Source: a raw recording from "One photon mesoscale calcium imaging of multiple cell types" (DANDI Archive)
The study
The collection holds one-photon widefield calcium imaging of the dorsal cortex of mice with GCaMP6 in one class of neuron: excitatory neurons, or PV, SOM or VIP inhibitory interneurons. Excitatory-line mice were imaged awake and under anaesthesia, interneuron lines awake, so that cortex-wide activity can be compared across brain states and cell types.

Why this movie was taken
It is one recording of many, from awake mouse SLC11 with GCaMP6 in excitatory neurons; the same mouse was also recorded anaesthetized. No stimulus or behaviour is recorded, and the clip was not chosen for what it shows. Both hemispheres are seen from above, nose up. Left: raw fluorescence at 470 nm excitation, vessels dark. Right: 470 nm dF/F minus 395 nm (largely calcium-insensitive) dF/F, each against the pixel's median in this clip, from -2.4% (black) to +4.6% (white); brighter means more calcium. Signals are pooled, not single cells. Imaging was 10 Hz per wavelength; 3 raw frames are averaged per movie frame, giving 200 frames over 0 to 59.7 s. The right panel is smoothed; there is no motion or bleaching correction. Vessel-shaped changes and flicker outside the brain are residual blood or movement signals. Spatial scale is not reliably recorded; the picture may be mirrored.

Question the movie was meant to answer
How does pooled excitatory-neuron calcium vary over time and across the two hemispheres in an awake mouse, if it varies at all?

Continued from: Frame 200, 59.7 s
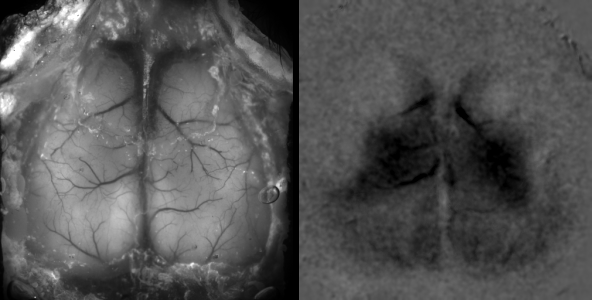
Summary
Excitatory cortical neurons report spiking through GCaMP6 as calcium enters, and each area's signal pools many cells. Shared thalamic and arousal input, callosal links and local circuits probably set the patterns; none was measured here.

From 0 to about 41 s, posterior lulls (deepest near 8.7, 15.9 and 22.5 s) alternated with brief bilateral rises (9.3-9.9, 15.0, 24.0, 28.5 s), frontal or lateral events (19.5-20.4, 23.7, 38.4-39.0 s) and a broad burst strongest in retrosplenial cortex (31.5 s). Retrosplenial cortex then flipped between low and raised states every 0.3 s from 34.2 to 35.4 s. At 41.4 s a compact mirrored pair, probably barrel cortex, became active.

Activity then strengthened into repeated surges peaking near 43.8-44.1, 48.3 and 51.6 s, centred on somatosensory-parietal and visual cortex, with a separate visual peak at 46.5 s and medial frontal areas joining at times. A fourth, mainly posterior rise had two peaks (55.2-55.5 and 56.4 s). From 57 s the signal collapsed across medial frontal and somatosensory-parietal cortex. Visual and retrosplenial areas partly recovered by 58.8 s, but the somatosensory-parietal pair remained about 2% low at 59.7 s, where blood volume probably deepens the loss of calcium signal without fully explaining it.

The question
Pooled excitatory calcium clearly varies, over fractions of a second to several seconds. The hemispheres usually change together: over the minute, matching areas correlate at 0.98 (retrosplenial), 0.96 (somatosensory-parietal), 0.94 (visual) and 0.65 (lateral), against 0.59 on average for unmatched areas across the midline. Before the surges, visual and lateral pairs are looser (0.76 and 0.41). Stronger symmetry near the midline agrees with other awake mice [PMC6510533]. Matching is incomplete: the stronger lateral side switches between 16.5 and 17.7 s, and at 48.9 s the two sides favour different foci.

The movie answers the descriptive question clearly in pattern, but only partly in size and cause. The surge peaks at 43.8, 48.3 and 51.6 s are also visible in the uncorrected fluorescence. The plateaus after them are not: the uncorrected signal falls below its median, and the corrected one stays high because the calcium-insensitive reference falls more, so blood over-correction may prolong them. 0.3 s averaging hides faster events, and one minute from one mouse without recorded behaviour cannot show what drives the changes.

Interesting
1. Lateral vessels darkened after each of the first three surge peaks, roughly 0.6-1.8 s later, and the calcium-insensitive reference fell about 1 s after calcium rose. This could be neurovascular coupling that outlasts correction. Moderately sure of the timing, less of the cause: streaks outside the brain follow the reference closely (correlation 0.89), so movement and blood volume cannot be separated. Test by measuring haemoglobin with two-wavelength reflectance imaging, with body video, and repeating in GFP-expressing mice.

2. The somatosensory-parietal pair, among the strongest sites in the surges, was the most depressed at 59.7 s, while visual cortex lay nearer its median. Adaptation or local inhibition could protect against runaway excitation. Low confidence, because blood and the clip-median baseline also shape the trough, although the reference had more than half recovered. Test with electrical recording of spikes there and imaging of PV and SOM interneurons.

3. Retrosplenial cortex alternated by about 2% between successive frames at 34.2-35.4 s on both sides, in the uncorrected fluorescence but not the reference. This could be a midline rhythm driven by anterior thalamic or local recurrent circuits. Moderately sure it is neuronal; its true frequency is unknown, because it sits at the limit of 0.3 s sampling. Test with the unaveraged 10 Hz frames, or with faster imaging and field-potential recording there.

